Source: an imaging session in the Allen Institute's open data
# Three beats for one flash: inhibitory neurons in the visual cortex of a still mouse

When this mouse sat still, the inhibitory neurons of her primary visual cortex answered a single flash of a familiar picture three times. They rose together at 0.08, 0.30 and 0.56 seconds: as the picture came on, as it went off, and once more well after the screen had gone grey. When she moved, the first two beats fused into one larger response and the third all but vanished. She detected picture changes well even while her cortex was ringing in this way.

A slower process ran underneath. Many of these neurons were more active in front of a blank screen than during the pictures, and that one property predicted much of what they did when an expected picture failed to appear. It also went with an odd bias: of eight pictures, the same one became the favourite of 60% of the cells as it repeated.

## The circuit and the experiment

Inhibitory neurons are a minority in cortex, but they control when the excitatory majority can fire. Other work divides them into families. Parvalbumin cells inhibit cell bodies and closely follow local excitation. Somatostatin cells inhibit dendrites. VIP cells mainly inhibit other inhibitory cells, and neurogliaform cells, common in the outermost layer, spread slow inhibition widely. Here all the families carried the same fast calcium indicator, jGCaMP8s. They could be watched together but could not be told apart.

The recording, from the Allen Institute, follows 531 neurons in one female mouse almost four months old. They lay in eight planes from 42 to 310 µm deep, roughly layer 1 to the bottom of layer 2/3, each imaged about 11 times a second. Activity is given as the percentage change in fluorescence (ΔF/F).

For an hour, one of eight natural images from the training set flashed for 0.25 s every 0.75 s. The image repeated until it changed, and a lick after a change earned water. On 146 occasions a flash was left out. Five minutes of blank grey screen came before and after the task, and a short repeated film ended the session.

The mouse hardly ran. She averaged under 1 cm/s, alternating between stillness and brief shuffles of the wheel. For 52 minutes she caught 113 of 132 changes (86%), with a median reaction time of 0.40 s. She was also impulsive, licking at 17% of unchanged flashes. Then she quit, perhaps sated, and let the last 41 changes pass. This one late stretch shows the same cells without her participation.

## 1. In stillness, a flash makes the inhibitory network ring at about 4 Hz

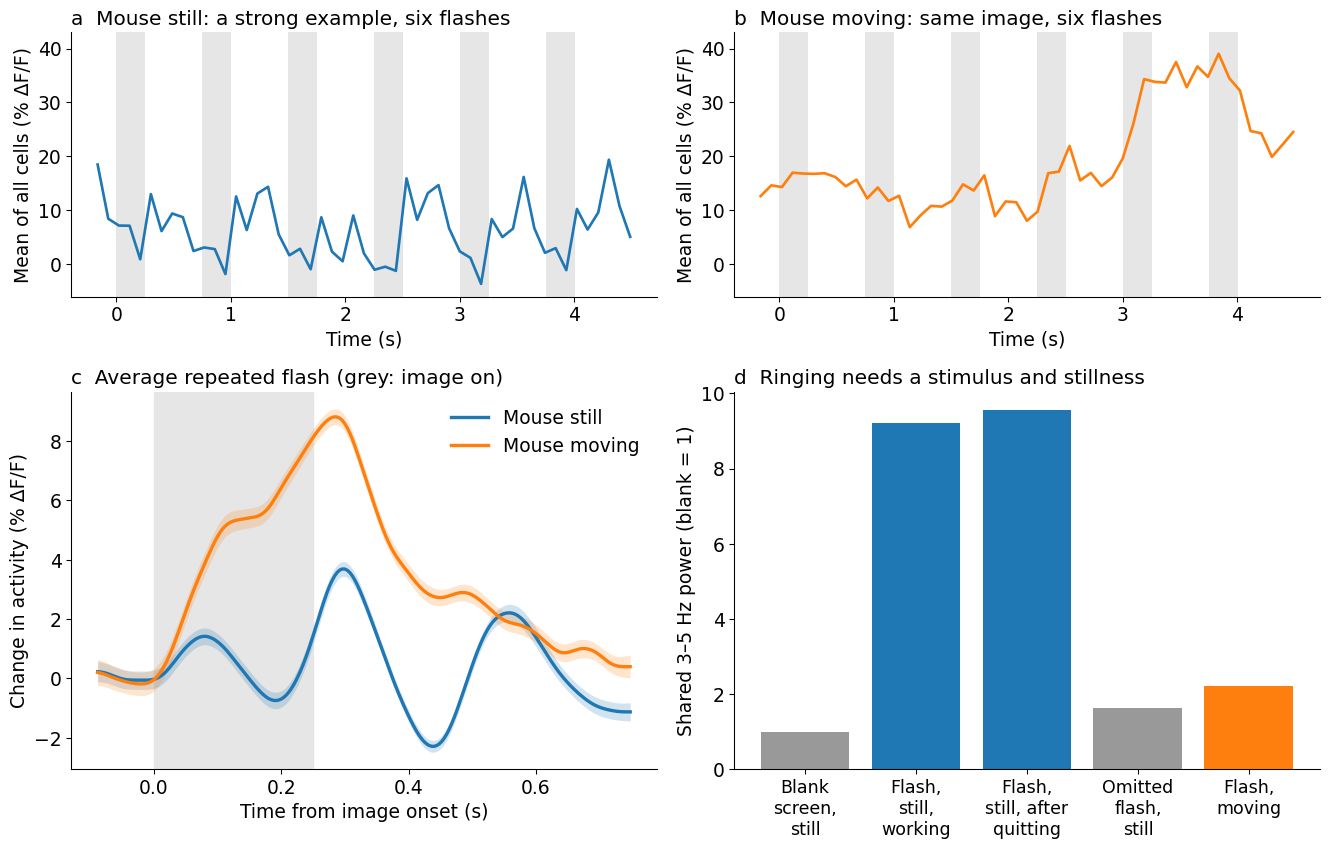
The three beats spanned about 6% ΔF/F from trough to peak in the population average, and could be seen on single flashes. The third beat is the telling one, since nothing happens on the screen at that moment. It was present in 429 cells (81%), including 38 of the 39 cells nearest the surface. The top and bottom of the column beat together, with a coherence of 0.78, where 1 means perfect locking.

Power shared among cells at 3–5 Hz was 9.3 times its blank-screen level after flashes seen in stillness, and 2.2 times during movement. Stillness gave more ringing in all 30 two-minute stretches that allowed the comparison. About half of the still flashes (47%) rang more strongly than almost any moment of blank screen, against 7% of flashes during movement. Movement changed the form of the response while enlarging it: the single peak reached 9% ΔF/F, against 4% for the tallest beat in stillness.

The ringing needed a fresh push from every flash. When one was omitted, no fourth beat appeared and power fell at once to 1.6 times the blank level, returning with the next flash. The network rebounds once and does not keep the beat alone.

The stimulus sets much of the timing. A quarter-second flash lasts exactly one 4 Hz cycle, and the first two beats follow its onset and offset. Flash lengths varied slightly, and flashes 33 ms longer delayed the second and third beats by about 20 ms without delaying the first. The third beat is thus largely an echo of the image's disappearance. The continuous film produced only a faint shoulder of power near 4 Hz, so it is unclear whether the circuit favours that frequency in its own right.

Brain motion is an unlikely source, because the rhythm was strongest when the wheel was at rest. The surrounding mesh of inhibitory fibres, the neuropil, rang almost as strongly as the cell bodies and probably inflates the cell count. With its signal subtracted in full, 61% of cells still showed the third beat.

Electrical recordings have found a similar 5 Hz response in mouse visual cortex that emerges as stimuli become familiar (Gao and colleagues, 2021). Related 3–5 Hz rhythms have been tied to the loop between thalamus and cortex (Nestvogel and McCormick, 2022). A plausible mechanism here is silence followed by rebound in that loop, with inhibitory cells recruited on the rebound and arousal damping it. Neither the thalamus nor the role of familiarity was tested in this session.

## 2. The ringing does not mean the mouse has stopped attending

Slow, synchronous activity is often read as disengagement. Here, as long as the mouse was still, ringing was about equally strong while she worked (9.2 times the blank level) and after she quit (9.6 times). Of 127 comparable changes, she caught 58 of 64 that followed stronger ringing and 51 of 63 that followed weaker ringing. With the image, her movement and the time in the session taken into account, ringing had no reliable relation to her hits, reaction times or impulsive licks.

It also cost the cells little information. Forty cells identified the image on 71% of the most strongly ringing flashes and 75% of the weakest. The whole population reached 99% on both.

A new image cut the ringing to 2.7 times the blank level while she worked, against 7.1 times after she quit. But she moved the wheel on 124 of the 132 changes while working, and on only 7 of the 41 afterwards. Ringing was just as low on those seven, and on the changes she missed while working. Movement, or the arousal that comes with it, is enough to explain the difference.

## 3. An omitted flash sends cells towards their blank-screen level

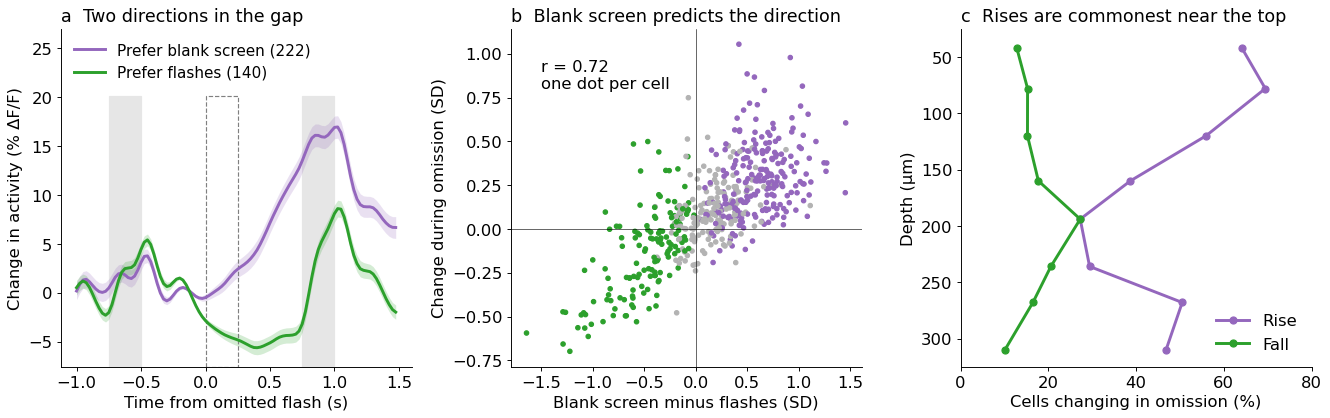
In the long gap left by an omitted flash, 253 cells (48%) increased their activity and 89 (17%) decreased it. About a third rose even with the wheel at rest. The rise built up until the next image arrived. Such ramps are well known in VIP cells in this task (Garrett and colleagues, 2020) and are sometimes interpreted as signals of expectation or surprise.

The blank-screen periods suggest a simpler account. With the mouse still, 222 cells were clearly more active during both blank periods than during the neighbouring minutes of flashes, and 140 were less active during both. During an omission the first group climbed by 10% ΔF/F and the second fell by 4%. Across all cells, preference for the blank screen predicted the omission response with a correlation of 0.72. The relation held at every depth, for either blank period alone (0.61 each), and for omissions without movement (0.66).

About half of the variation between cells therefore needs no prediction about the missing image. The flashes probably hold one set of inhibitory cells down while driving another, and a longer gap lets both relax. This fits the known suppression of VIP cells by high contrast (Millman and colleagues, 2020). It also fits spike recordings in which visual cortical firing ramps through an omission without a break (Nitzan and Buzsáki, 2025).

The account is incomplete near the surface. Rising cells made up 68% of those above 100 µm, 32% at 160–236 µm and 49% in the two deepest planes. Blank-preferring cells were no more common near the surface, but they rose about twice as far there, relative to their usual fluctuations. They may recover faster, or they may receive an additional signal from the long-range fibres of layer 1.

The mouse herself reacted mainly to the image's return. She licked during 7% of omissions but at 59% of the flashes that followed, as though a longer gap made the old image look new. The size of the ramp did not reliably predict those licks.

## 4. One image sets most of the population to a higher level

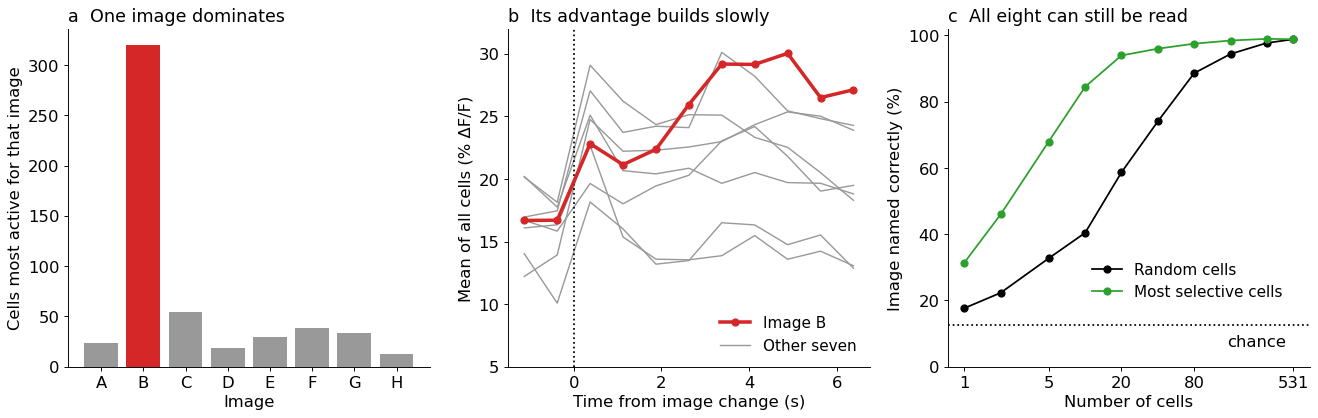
Of the 531 cells, 320 were most active during repeats of the same image, here called B. The next most popular image had 54 cells. Because the cells fluctuate together, even shuffled image labels typically give a winner with about 200. But B's count recurred in the two halves of the session, with 316 and 315 cells, and its lead in mean activity exceeded that of the shuffles (p < 0.001). The mouse moved no more during B. With her sitting still, mean activity was 25% ΔF/F during B and 7–13% during the other seven.

The advantage developed slowly. On its first flash B was the favourite of only 8% of cells, and brought the population to an unremarkable 23%, within the 18–29% range of the others. Activity then climbed to 29% by the fifth flash, three seconds later, while for most images it fell or levelled off. In the cells most strongly tuned to B, it stayed high between flashes and through omissions.

Cells that favoured B tended to be those that favoured the blank screen (correlation 0.58). Ringing during B was among the weakest, at 5 times the blank level, whereas one of the images that left the population least active produced the strongest, at 18 times. These differences in ringing recurred between the earlier and later parts of the session (correlation 0.85).

One guess is that B places little contrast in the part of the visual field that this patch of cortex sees, and so triggers less suppression and rebound than other images. Part of the preference would then be release from suppression. B is no blank to these cells, however, since a change to it evoked a response of ordinary size. The pictures were not available to check the guess, and a slow arousal response to B remains possible. The mouse caught only 10 of 16 changes to B and 8 of 15 to one other image, against 91 of 96 for the remaining six.

## 5. Weakly tuned cells add up to a precise and stable code

Almost no cell ignored the screen. Activity was locked to the flash cycle in 528 cells, 515 followed the film reproducibly, and every cell responded to some feature of the task's stimuli. This is an upper estimate, since silent cells are hard to find in such recordings and neuropil contributes some signal.

Most cells (91%) distinguished among the images, but weakly. Image identity accounted for a median of 11% of a cell's flash-to-flash variation, and for more than 20% in only 96 cells. Together, however, the cells identified the image on 99% of repeated flashes held out for testing, where chance is 12.5%. Twenty random cells gave 59% and eighty gave 89%, while the twenty most selective gave 94%. No depth was privileged: 39 cells from any one plane gave 66–80%. Forty cell bodies (74%) clearly outperformed forty patches of neuropil (52%). These scores benefit from calcium left by earlier flashes; from each flash's own rise, the whole population scored about 70%.

Preferences barely drifted. A cell's profile across the eight images had a median correlation of 0.80 between the first and second half hours, close to the 0.86 between interleaved samples. Two thirds of cells kept the same favourite, against 35% expected from the shared bias towards B. A readout learned in the first 15 minutes was 97% correct in the last 15, during which the mouse quit.

Inhibitory cells are thought to pool input from many differently tuned excitatory neighbours. Small, fixed imbalances in that pooling would produce just this combination of broad tuning and reliable differences between cells.

## 6. The cells register a change whether or not the mouse acts

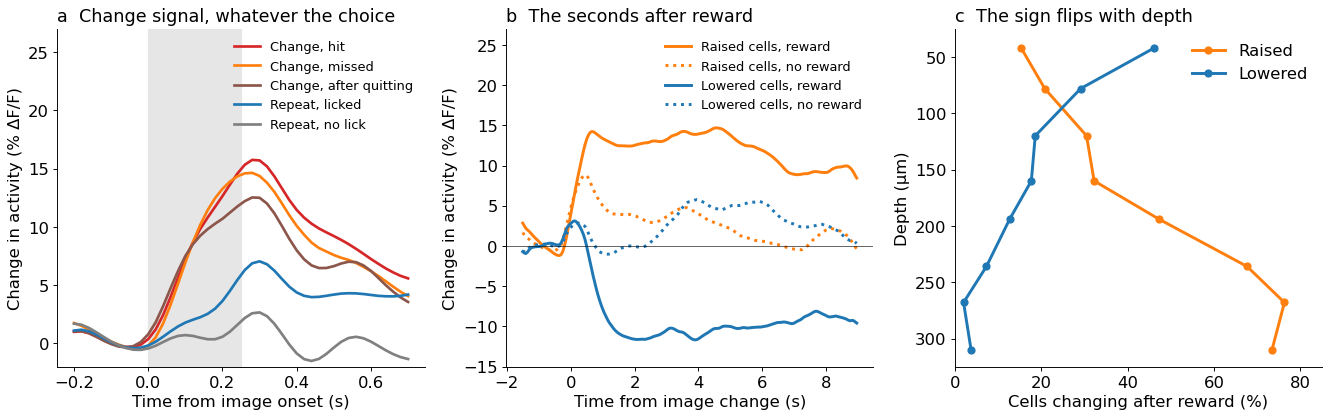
A new image evoked a larger response than the preceding repeat in 486 cells (92%, or about 70% with the neuropil subtracted in full), and a smaller one in a single cell. Allowing for calcium left over from earlier flashes, the population response was about 2.5 times larger.

In the first 0.2 s, well before the typical lick, the rise was 9.3% ΔF/F on hits, 9.4% on the 18 comparable misses and 8.6% after the mouse had quit. Repeated images gave 0.4% when she withheld and 2.3% when she licked by mistake. Her impulsive licks were therefore not preceded by anything like a full change response.

From this early activity, the population ranked a change above a repeat 90% of the time, and ten random cells managed 77%. It ranked an impulsive lick above a withheld one only about 55% of the time, where chance is 50%. The pattern across cells was recognised as a change on 75% of hits and about 55% of unanswered changes, but most of those came after she quit, and the few earlier misses did not differ reliably from hits.

The probable source is adaptation. Inputs carrying the repeated image weaken, a new image recruits fresh ones, and broadly connected inhibitory cells report the total. Whether that signal leads to a lick seems to be settled mostly elsewhere.

## 7. After a reward, a third of surface cells fall while deep cells rise with movement

Between one and three seconds after a rewarded change, the column divided. Below 200 µm, 73% of cells were more active than before and 4% were less active. Above 100 µm, 19% were more active and 35% less, and in the topmost plane 46% were lowered. On trials not used to select them, raised cells gained 12% ΔF/F and lowered cells lost 11%. Both shifts were still largely present eight seconds after the change.

The two effects seem to have different causes. The mouse shuffled as she drank, and wheel movement accounted for nearly all of the rise. Movement was a strong influence throughout the session: 86% of cells increased their activity with it, and the deep cells followed it best, with a median correlation of 0.43 at 268 µm against 0.12 at 42 µm. Ten random cells predicted 34% of the second-to-second variation in wheel speed, and the whole population 52%.

The fall was undiminished when wheel movement was taken into account. It was absent at the same delay after unrewarded changes and after brief impulsive licks. It also belonged to the cells themselves: their uncorrected fluorescence dropped in 65 of the 78 lowered cells, while the surrounding neuropil dropped around only 9. Reward and the sustained licking that goes with it cannot be distinguished here.

This runs opposite to the cortex-wide activation of VIP cells by reward (Szadai and colleagues, 2022), so the lowered cells may belong to another family. Inhibitory subtypes, including those of layer 1, are known to differ in the sign of their response to arousal (Bugeon and colleagues, 2022). General inhibition from below is an unlikely cause: when she shuffled without a reward, the deep cells rose at least as far, yet the lowered cells gained 5%. One guess is that a signal tied to drinking reaches layer 1 through long-range fibres or a few somatostatin cells. That would shift which neurons control the tips of excitatory dendrites for several seconds after each success.

## What this session shows

In this one patch of cortex, inhibition was governed by several things at once. The image set each cell's sustained level, a change added a brief surge in most cells, and a flash produced one wave or three depending on whether the mouse moved. These are measurements from a single mouse on a single day, without pupil size, excitatory cells or molecular identities. The thalamic origin of the ringing, the low contrast of image B and the families assigned to each response remain hypotheses.

